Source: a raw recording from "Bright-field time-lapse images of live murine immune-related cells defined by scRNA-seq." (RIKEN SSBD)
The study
Single live mouse cells were filmed in bright field, then isolated by an automated cell picker and profiled by single-cell RNA sequencing, which gave each cell its type. One set covers three cell lines (T cell, leukemia, hematopoietic progenitor); another covers primary blood CD4+ T, CD8+ T and B cells.

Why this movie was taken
It is one of many recordings in a collection that pairs a cell's appearance over time with its sequenced type, and was not chosen for any event. This cell was typed as the leukemia line; the three lines were apparently imaged as a mixture (inferred from the file name). No treatment or control is recorded. Greyscale transmitted light, Nikon Ti2-E, 20x objective, one focal plane; brightness is optical contrast and depends on focus, with no fluorescent marker. 30 frames, 1 min apart, 0 to 29 min. Field 32 x 32 µm, 0.08 µm per pixel after 4x enlargement from 100 x 100 pixels, so fine detail is limited. The crop appears re-centred on the cell in each frame, so travel cannot be measured and debris may seem to shift. No scale bar or clock is visible in the frames supplied.

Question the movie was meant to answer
What do this cell's shape, outline and internal texture look like over 29 min, and do they change?

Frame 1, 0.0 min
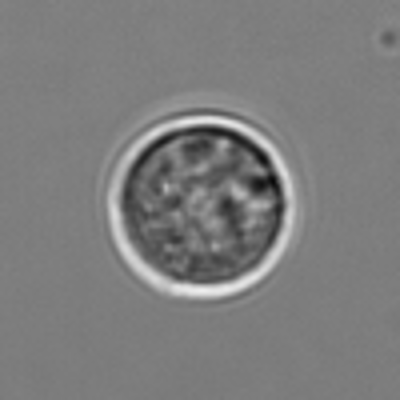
This leukemia cell is a single blood-lineage cell living unattached in medium, and it is resting as a nearly perfect sphere. In suspended cells generally, a thin actomyosin cortex under the plasma membrane pulls evenly inward against cytoplasmic pressure, which rounds the cell. The smooth, unbroken outline here, with no bleb, uropod or leading protrusion, fits balanced cortical tension and an intact membrane. The cell is about 13 to 15 µm across, large beside the 6 to 8 µm typical of resting blood lymphocytes and in keeping with a growing, cycling line.

Inside, a leukemic blast usually carries a large nucleus in a narrow rim of cytoplasm packed with mitochondria, vesicles and ribosomes. The coarse mottling throughout this cell probably mixes chromatin with such organelles, but no nuclear border can be traced in this unlabelled view. A dense spot beneath the membrane on one flank may be a granule, a vesicle or a small fold. The round shape alone does not show mitosis, since suspended cells are round in interphase too, and no metaphase plate or furrow is evident.

The recording applies no known stimulus. It asks whether the cortex holds this shape, and whether the contents rearrange, over 29 min before the appearance is paired with the transcriptome.

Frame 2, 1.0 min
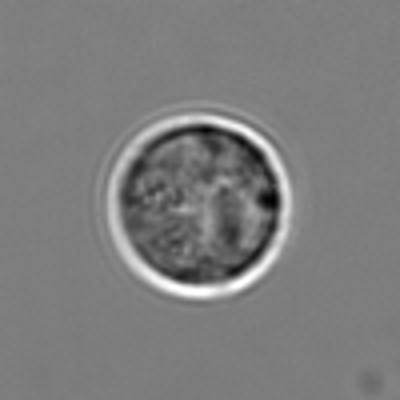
The leukemia cell keeps its spherical shape while its contents change their arrangement within one minute. Its outline stays smooth and its diameter is essentially unchanged, so cortical tension and cell volume appear balanced, with no bleb or protrusion starting.

The dense body under the membrane is still there, about 1.5 µm farther along the cortex. A dark patch near the neighbouring edge seems to have shifted in the same sense by a similar angle, roughly 15°. That shared shift suggests the unattached cell rolled slightly, as cells in suspension readily do, rather than a motor carrying one granule. Elsewhere the mottling does not match a simple turn: one half is now finely granular, and an elongated dark region is clearer in the other. Organelle jostling probably contributes, but tilting or a small focus change would also bring different layers into view. The spot's persistence favours a granule, vesicle or lasting fold over a brief membrane ruffle.

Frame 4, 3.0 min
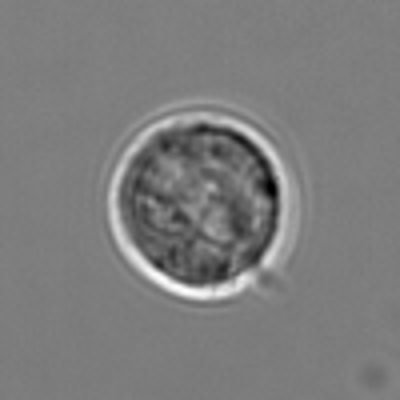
The leukemia cell clearly breaks its smooth outline for the first time at 3 min. At 2 min its edge halo only pales, by about 40% over 1 µm beside the dense body, and by 3 min that spot no longer stands out. At a different site, a small, blurred body about 1 to 2 µm across now sits outside one flank and interrupts the edge halo. A faint crescent widens the halo along the neighbouring membrane. The cell is probably extending a small protrusion with a thin ruffle beside it, driven by actin assembly, or forming a bleb where membrane lifts off the cortex. A drifting particle or vesicle touching the surface could look the same, so persistence and attachment in later frames will matter.

The rest of the cell stays near-spherical at similar size, so any loss of cortical balance is local. The dense submembrane body barely moves up to 2 min, then shifts about 1 µm backward and flattens against the edge. The outer mottling turns back by a similar 12° or so, which suggests the cell rocked back rather than rolled steadily one way. Coarser internal patches also appear by 3 min, through organelle rearrangement, tilting or a focus change.

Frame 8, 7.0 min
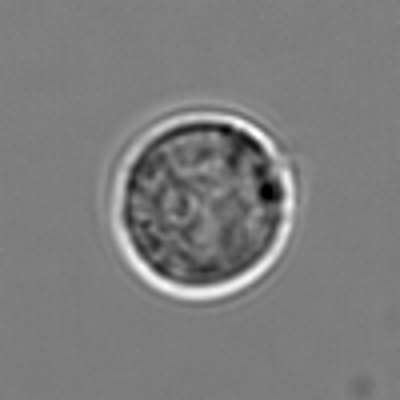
The leukemia cell quickly loses its first clear surface disturbance, then disturbs its surface again elsewhere. By 4 min the outside body and the crescent have gone, and the outline stays smooth through 6 min. That brevity fits a small protrusion or bleb that the cortex drew back in, although a particle that drifted off would look the same. At 7 min the edge halo breaks over nearly 2 µm beside the dense body, about 75° around from the first site, and the membrane next to it bulges slightly. Short-lived local weakening of the cortex or local actin assembly could explain both.

The cell also probably turns in the image plane as this second break appears: between 6 and 7 min the mottling around the nucleus-to-membrane zone and the dense body shift together by about 14°. That turn is far too small to have carried the first site to the second. The dense body moves about 1 µm inward by 6 min, then appears rounder and darker near the edge at 7 min. This favours a granule or vesicle over a membrane fold, though tilting or focus could contribute. The cell's diameter is unchanged, so its volume seems steady.

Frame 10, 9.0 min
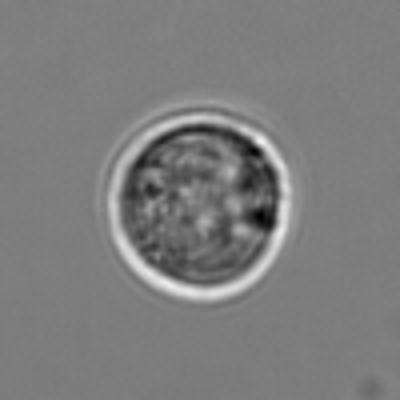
The leukemia cell restores a continuous outline within a minute of its second clear surface disturbance: the break beside the dense body is gone at 8 min and does not reopen at 9 min, when the halo is only slightly beaded and pale along the neighbouring flank. Repeated brief disturbance followed by recovery fits small blebs or protrusions that the actomyosin cortex draws back in, although the 7 min break could also have been a particle passing the edge. The cell's diameter holds, so its volume still looks steady.

The dense body shifts about 2.3 µm along the cortex between 7 and 8 min, then barely moves, and by 9 min it has become a wedge pointing inward. The rest of the contents do not clearly follow that first shift, so a pure in-plane roll does not explain it. Tilting, cortical flow or motor transport could contribute. The wedge may be several granules or vesicles clustered together, or one body seen at another depth, which leaves the earlier single-granule reading less certain. The mottling is replaced between 7 and 8 min but then keeps its pattern through 9 min, the best-preserved minute so far. The organelles can therefore hold their places for a minute, and the larger changes in between come in jumps, through cell movement, organelle movement or focus.

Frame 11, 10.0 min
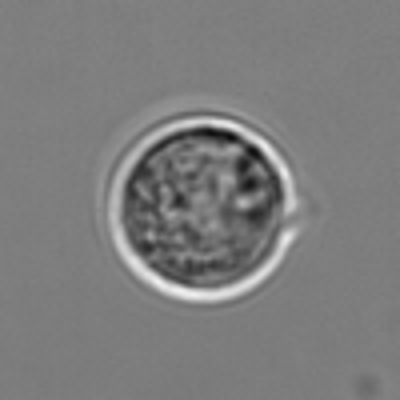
The leukemia cell disturbs its surface for a third time, and this site looks the most like a true membrane extension. Between 9 and 10 min the edge halo opens over roughly 2 µm beside the wedge, its ends flare outward, and a faint body reaches 2 to 3 µm into the medium. The flared ends suggest membrane continuing into a neck, so a bleb or small actin-driven protrusion is now likelier than a passing particle. Its low contrast fits a thin or organelle-poor extension. The rest of the cell keeps its shape and diameter, so the cortex still holds elsewhere.

The wedge fades to a diffuse patch while two dark bodies farther around the same flank sharpen, so its contents may have dispersed or left focus. Tilting could also have swung an existing protrusion into profile, in which case the earlier disturbances need not have been separate extensions and retractions.

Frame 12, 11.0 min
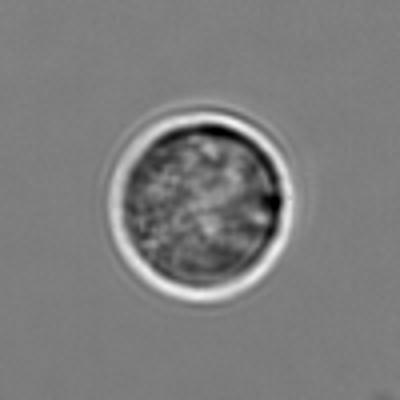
The leukemia cell closes its third surface break within a minute: the edge is continuous again and the faint body outside has gone, while the cell's diameter is unchanged. In other cells, blebs are typically drawn back in a minute or two as actin and myosin rebuild under the detached membrane, so this timing fits a bleb, though a small protrusion could also retract or tilt out of profile.

A very dark body now presses against the membrane about 1 to 1.5 µm from the former opening, where the edge is slightly thinned. One of the two earlier dark bodies probably moved there, since the bright spot beside it shifted about 2 µm the same way. Their shared movement suggests tilting or local flow toward the cortex more than transport of one granule; retracted, folded membrane is another possibility. The interior looks softer and the dark rim thicker, so a focus change probably explains part of the altered texture.

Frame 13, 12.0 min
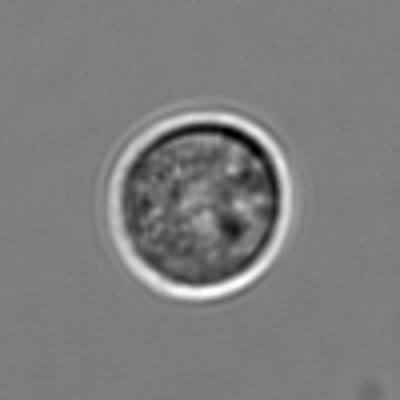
The leukemia cell now has an even, unbroken edge, and the slight thinning left beside its third surface break has filled in. No new bleb or protrusion replaces it and the diameter is unchanged, so the cortex appears to have regained balanced tension with little change in volume.

The main change is inside. The very dark body has left the membrane, and a softer dark body now lies about 3 to 4 µm away, toward the cell centre. If it is the same body, a granule or vesicle cluster fits better than the fold of retracted membrane suggested at 11 min, although tilting could carry a surface feature inward in projection. The bright spot no longer keeps its place beside the dark body, and a second dark patch with its own bright neighbour appears nearer the edge. A simple in-plane roll cannot explain this; tilting, organelle movement, or different bodies entering focus probably contribute.

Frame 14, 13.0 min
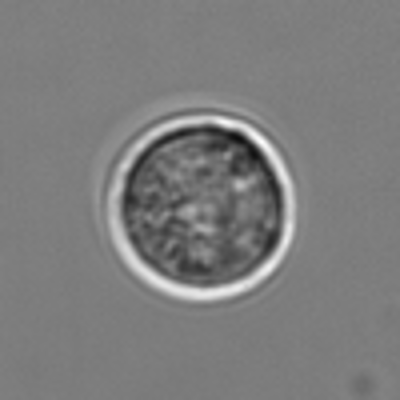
The leukemia cell's edge becomes slightly uneven again, but without the open break seen at 10 min. On the flank nearest the paired dark patch and bright spot, the membrane bends in a shallow kink and runs straighter beyond it, and a fainter irregularity appears on the opposite flank. Uneven pull by the actomyosin cortex could flatten the surface this way, as could the base of a small bleb or fold seen obliquely. A faint crescent outside the membrane between these sites may be a thin, out-of-focus ruffle or only a focus effect. The diameter is nearly unchanged, arguing against much volume change.

Inside, the compact dark body near the centre is gone, and no single patch clearly replaces it. The two bright spots both move roughly 1 to 1.5 µm the same way, and the dark patch near them shifts less. This suggests the cell tilted or its cytoplasm flowed locally, probably taking the dark body out of focus, although it could also have dispersed.

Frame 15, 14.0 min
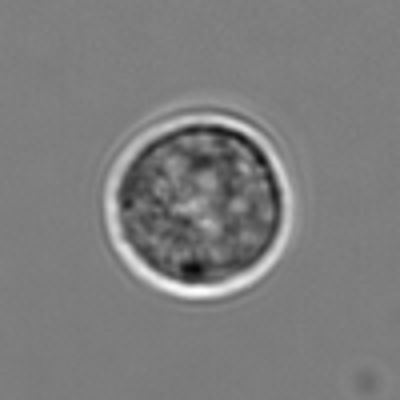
The leukemia cell smooths most of the unevenness from a minute ago: the kink on the flank near the bright spots eases, although the membrane there still runs rather straight, and the faint crescent outside is gone. A small step now marks the edge on the opposite flank. The diameter is unchanged, so these look like minor, local shifts in cortical tension or focus, with no clear bleb.

Inside, a compact, very dark body stands about 1 µm from the membrane where a diffuse patch lay at 13 min, and a smaller one sharpens beside another stretch of membrane. Both darken almost in place while the fine mottling softens, so existing granules or vesicles probably came into focus; clustering is also possible. The two bright spots each travel about 1.5 µm along their flank, while the central bright patches barely move. That mismatch rules out a simple in-plane roll and leaves local flow, organelle movement or partial tilt. The large body's link to the one lost at 13 min is unproven.

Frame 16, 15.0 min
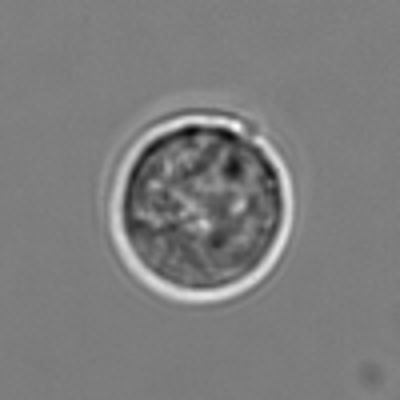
The leukemia cell opens its surface for a fourth time, close to the flank whose membrane had run rather straight a minute ago. The edge is interrupted over about 1.5 µm, its ends are thickened, and a faint body reaches roughly 1 to 2 µm outward. This resembles the 10 min site, so a small bleb or actin-driven protrusion is likely again; the straight stretch may have been its base, still out of profile. The cell's diameter is nearly unchanged, so the cortex apparently holds elsewhere.

Inside, the large dark body near the opposite membrane is gone, while one compact body now stands about 3 µm from the opening and a smaller one near the cell centre. The old body could have reached the central position, about 3 µm away, but neither match is certain. The central bright patches barely move, which argues against whole-cell rolling in the image plane. Local organelle movement is therefore likely, although crisper texture suggests that a focus change also brought other granules or vesicles into view.

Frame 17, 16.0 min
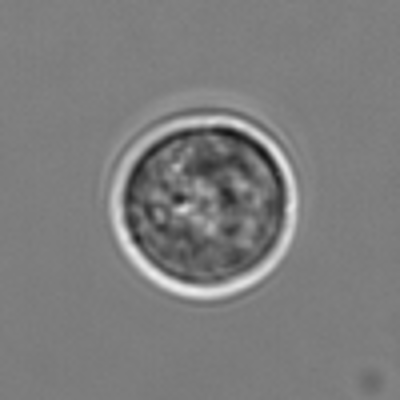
The leukemia cell closes its fourth surface opening within a minute, leaving a smooth edge with no outside body or obvious scar. All three clear edge breaks, at 7, 10 and 15 min, were gone one frame later, so each disturbance was visible for under two minutes. That fits blebs or small protrusions drawn back by the actomyosin cortex, although tilting out of profile is still possible. A slight unevenness about 60° around the membrane from the closed site is too faint to call a new bleb. The diameter is nearly unchanged, so little volume seems to have been gained or lost.

Inside, the compact body near the old opening is gone, and a more diffuse dark patch lies about 2 µm deeper. A new dark body with a bright neighbour sharpens on the opposite side of the centre, perhaps a refractile granule or vesicle entering focus. The central bright patches no longer hold their places, so tilting or cytoplasmic rearrangement is now likelier than movement of a few organelles alone.

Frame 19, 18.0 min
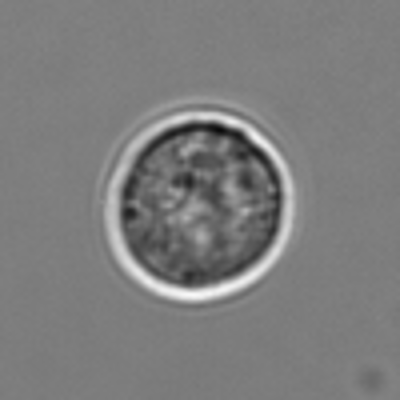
The leukemia cell roughens one stretch of its surface and then dents it, without opening it. At 17 min it is still nearly round, with one small kink in the edge, a beaded stretch beside it and a faint trace just outside. Tiny folds or thin protrusions would look like this, as would small particles on the surface. By 18 min the beads are gone and a shallow notch over about 2 µm has formed roughly 30° from that kink; the edge stays continuous. The actomyosin cortex probably pulls harder there, or the membrane beside it bulges slightly; an obliquely seen fold would look similar. The opposite side is broader and some stretches run straighter, but overall size is almost unchanged, so tension seems uneven with little volume change. A one-sided, shallow dent gives no evidence for a cleavage furrow.

Inside, a very dark body appears at 17 min about 2.5 µm from the dark body seen at 16 min, then moves about 1 µm and fades into a paler, two-lobed patch. It may be a cluster of granules or vesicles loosening, or tilting out of focus. Other dark spots now sit under the membrane on two flanks.

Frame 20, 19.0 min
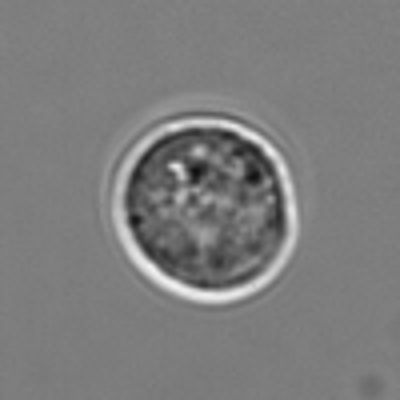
The leukemia cell mostly relaxes the dent it made a minute ago but changes its whole outline, becoming slightly oval, about 14.4 by 15.3 µm. The notch fades to slight waviness, while the membrane beyond it runs straight and ends in a low, rounded shoulder where the dark rim pales. A second flank, about 90° around from the shoulder, flattens by about 0.3 µm. The edge stays continuous and the enclosed area is little changed, so the actomyosin cortex has probably shifted where it pulls hardest, with little volume change. The shoulder could be a broad, shallow bulge, and a thin bright arc just inside the adjoining membrane could mark its base or a fold, though defocus could also draw such a line.

Inside, the two-lobed patch is compact and very dark again, about 1 µm nearer the dented side, beside a sharp, curved bright body. This weakens the loosening-cluster idea from 18 min; tilt or focus fits better. A second dark body also darkens and shifts less than 1 µm the same way, while the submembrane spot on the opposite flank keeps its place, arguing against an in-plane roll.

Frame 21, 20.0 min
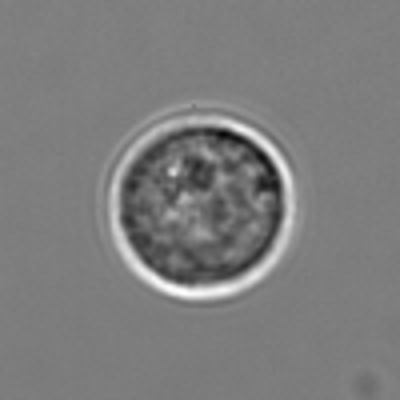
The leukemia cell returns to a nearly even sphere: the wavy stretch left by the 18 min dent is smooth, and the straight and flattened flanks and the low shoulder have rounded out. Its mean diameter is unchanged, so the actomyosin cortex has probably evened out its pull with little change in volume. The bright arc inside the membrane vanishes with the shoulder, which fits a shallow bulge or fold that flattened, though a focus change could remove both. The dark rim is thicker beneath the formerly wavy membrane, but the rim has been darker on this general side throughout the recording while the contents moved, so it is probably an optical effect and no evidence of gathered cortical material.

Inside, the compact dark body spreads almost in place into a paler, ring-like patch about 2 to 3 µm across, and its curved bright neighbour shrinks to a spot. Their joint change favours tilt or focus over dispersal of granules. The second dark body moves about 1.5 µm toward the membrane and nearly merges with the rim, while the opposite submembrane spot fades, so local movement or partial tilt also contributes.

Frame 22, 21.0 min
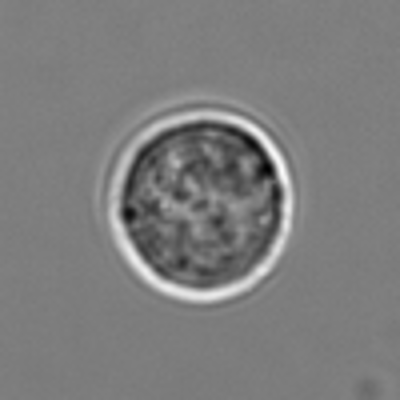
The leukemia cell keeps its edge closed and its diameter unchanged, but its surface is slightly less even than a minute ago. The membrane beside the darker rim runs straighter and meets a faint kink, where the rim thins just past the dark body. No bleb or protrusion extends, so the actomyosin cortex is probably pulling a little unevenly there, with little volume change.

Inside, that dark body darkens and shifts about 1 µm along the membrane, while the darkest stretch of rim moves the opposite way, toward it. This does not fit an in-plane roll, but it is weak evidence for cortical flow, because the rim stays dark on this general side whatever the contents do and its shading is probably optical. Tilt, or movement of the one body, is enough to explain it. On the opposite flank, a diffuse submembrane patch becomes a compact dark spot almost in place, more likely a granule or vesicle entering focus than one newly formed. The ring-like patch breaks up and its bright neighbour fades, while small dark spots appear deeper in. Dispersal is possible, but tilt or focus could also replace one layer of organelles with another.

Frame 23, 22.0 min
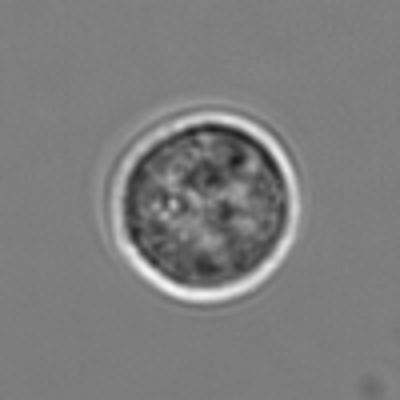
The leukemia cell probably turned by roughly 15 to 30° during this minute, because features on several flanks shift the same way around it. The dark submembrane body moves along one flank, the submembrane spot opposite follows by a smaller angle and fades, and dark patches near the centre and the far edge fit the same turn. The mottling away from the large body also matches best after a turn of about 18 to 25° and hardly matches without one. This weakens the 21 min idea that one body moved alone. It is evidence for whole-cell turning about as good as that at 7 min, in the opposite direction; an unattached cell can turn easily, although identities between frames are uncertain.

The large body also lies about 1.5 µm deeper, and a trio of bright spots has sharpened, so tilt or organelle movement probably accompanies the turn.

The earlier kink is gone, but one flank runs straighter and slightly wavy, and a small step marks the membrane past the faded spot. The edge stays closed and the diameter is unchanged, so cortical tension is slightly uneven without a clear bleb.

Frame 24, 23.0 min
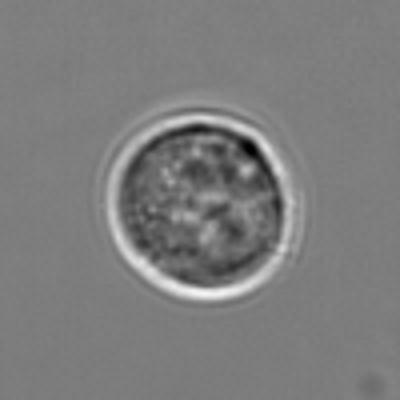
The leukemia cell loses its even roundness on two sides and becomes slightly oval, about 14.7 by 15.6 µm. On one flank a very dark body now sits against the membrane where the outline makes a blunt corner, and the membrane beyond it runs straighter. The membrane across the cell from that corner flattens too, by about 0.3 µm. The actomyosin cortex is probably under uneven tension, and the near-constant area argues against much volume change. A second irregularity marks the far end of the first flank, and a faint, beaded arc runs just outside the membrane there. It could be a thin, out-of-focus ruffle, a fold or the start of a protrusion, but no clear bleb extends.

If the dark body is the one seen a minute ago, it moved about 1.3 µm almost straight outward while its bright neighbour stayed nearby, so the turn at 22 min did not simply continue. Tilt or local movement of a granule or vesicle cluster fits better, although folded membrane could look similar. Next to the second irregularity, a dark arc separates a paler strip from the interior, perhaps an organelle-poor margin or the base of a shallow bulge. The bright trio gives way to finer spots, probably partly through focus.

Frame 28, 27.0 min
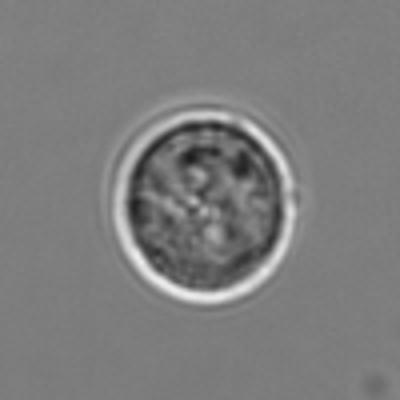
The leukemia cell holds the flattened flank opposite the blunt corner for several minutes, then rounds it out. The membrane there stays about 0.3 µm inside a round outline at 24 and 25 min, sharpening into a flat facet with two blunt ends at 25 min. It is still about two-thirds as flat at 26 min and has recovered only by 27 min. The actomyosin cortex probably pulled unevenly there for 3 to 4 min, counting from 23 min, then relaxed. At 27 min the cell is oval along a different axis, about 14.5 by 15.5 µm, with no clear volume change.

Small beads mark the neighbouring flank through 25 min, are absent at 26 min, and at 27 min one reappears with a faint outside body. A second spot of edge, near the top of the blunt-corner flank, also thins by about half over 1 µm at 27 min. They may be tiny folds or protrusions, or attached particles. Irregularity here lasts longer than the earlier breaks, so not every disturbance is as brief as those.

A dark body stays near the corner through 26 min, then lies about 1 to 1.5 µm deeper. A granule or vesicle cluster fits better than a fixed membrane fold. Another, faint near the facet before, becomes compact and very dark there only at 26 min, through tilt, focus or local movement.

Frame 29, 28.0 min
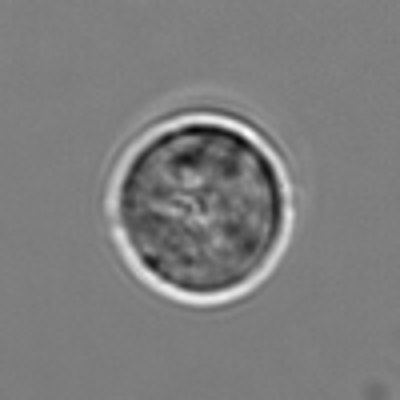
The leukemia cell rounds up from its slight oval, now about 14.8 by 15.3 µm. On the flank opposite the former bead site the edge steps outward by about 0.3 µm, and the halo thins by about half over 1 µm at the step, while the dark rim and submembrane patch beneath it pale. A shallow bulge, where the cortex has weakened or the membrane has lifted slightly, would look like this, but the displacement is close to the smallest this image can resolve, so tilt or focus could explain it alone. On the bead flank, the outside body has faded and only a tiny nick remains, and the other thin spot seen at 27 min has closed, so small folds or protrusions may have been drawn in, or particles lost.

Inside, two dark bodies and the bright body near one of them nearly keep their places, shifting less than 1 µm, and the whole texture is among the best preserved of any minute, which argues against much rolling. A very dark spot sharpens under the membrane where small mottled patches lay, and central bright beads give way to curved streaks. Granules or other organelles probably shifted locally or changed focus.

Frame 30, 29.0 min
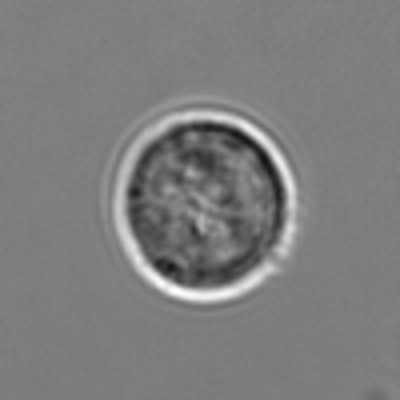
The leukemia cell opens its surface once more as the recording ends. The edge breaks over about 1 µm, with flared ends like those at 10 and 15 min. The site is about 35 to 40° around from the last nick, with small beads between, so a small bleb, fold or protrusion is likely, but its closure is not recorded. The broad bulge on the far flank has flattened, while a neighbouring stretch dips slightly. The cell is again a little oval, about 14.5 by 15.5 µm, so cortical tension has probably shifted without clear volume change.

The dark submembrane spot widens and moves about 1 µm along the membrane toward the break, opposite to the shift from nick to break, arguing against a simple roll. A second spot appears beneath the former bulge, probably through focus or local granule movement.

Over 29 min the cell stays near-spherical, with repeated small surface disturbances, changing internal texture and no sign of division.

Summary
This leukemia cell lives unattached and stays near-spherical, probably because an actomyosin cortex balances tension against cytoplasmic pressure. Roundness alone does not measure contractility, since detached HeLa cells still become spheres when ROCK is inhibited (PMC10165398). The cell stayed about 15 µm across to the outer edge for 29 min, with no clear volume change or sign of division. It became slightly oval, by up to 1 µm, at 19, 23 to 24, 27 and 29 min. Its surface was disturbed repeatedly. A small body appeared outside at 3 min, and the edge broke at 7, 10 and 15 min; each disturbance was gone one frame later. Small blebs or actin-driven protrusions are likely, most clearly at 10 and 15 min, but tilting or passing particles cannot be excluded. A last break at 29 min has no recorded outcome. Gentler changes also came and went: a dent at 18 min, a blunt corner at 23 min, a flank flattened from 23 to 26 min and a possible bulge at 28 min. Inside, dark bodies and mottling changed in most minutes through organelle movement, turning (best supported at 7 and 22 min, by about 15 to 25°), tilt and focus, which cannot be fully separated. The texture was best preserved from 8 to 9 and from 27 to 28 min.

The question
The leukemia cell is a near-sphere with a mostly smooth, continuous outline and coarsely mottled contents, carrying a few dark bodies often near the membrane. Its overall shape and size barely change (0, 21 and 29 min). Its outline does change, locally and usually briefly: breaks at 10, 15 and 29 min, a dent at 18 min and a flattened flank lasting 3 to 4 min. Its texture differs throughout, as 0, 15 and 29 min show. The movie answers clearly for shape and outline, but only partly for texture, because one focal plane cannot distinguish real rearrangement from tilt or focus. The darker rim on one side keeps its direction throughout and is probably optical. Smooth roundness is not a mark of the type: of three other recorded cells typed as this leukemia line, one is round with conspicuous tufts and rods, one is irregular and carries an attached small body, and one is elongated with a trailing tail.

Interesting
1. The cell opens and closes its edge within about two minutes without visibly changing size. This could be spontaneous blebbing, whose cycle takes about a minute (PMC4632591), or thin protrusions such as microvilli, which on lymphocytes reach several µm and turn over quickly (PMC7516127). Other cells typed as this line extend thin rods and ruffles, which makes actin-driven protrusions plausible here. I am moderately confident that these are membrane events, less so of which kind. Imaging every few seconds with membrane and F-actin reporters, with myosin II or Arp2/3 inhibited, would distinguish them.

2. The outside body at 3 min and the breaks at 7, 10, 15 and 29 min all fall within about 105° of the outline, in the part that also held the most prominent dark bodies in most minutes. The cell may keep a weaker or polarised cortical region and tumble little. Confidence is low: the grouping was noticed afterwards, five events could cluster by chance, and the part partly overlaps the optically darker side. Tracking orientation in 3D with ezrin and myosin reporters would test it.

3. Compact dark bodies repeatedly lie under the membrane. They may be granules, vesicles or lipid droplets; I am fairly confident they are real structures, but not of their identity or movement. Z-stacks with lysosome, lipid and mitochondrial dyes, plus nocodazole, would test both.

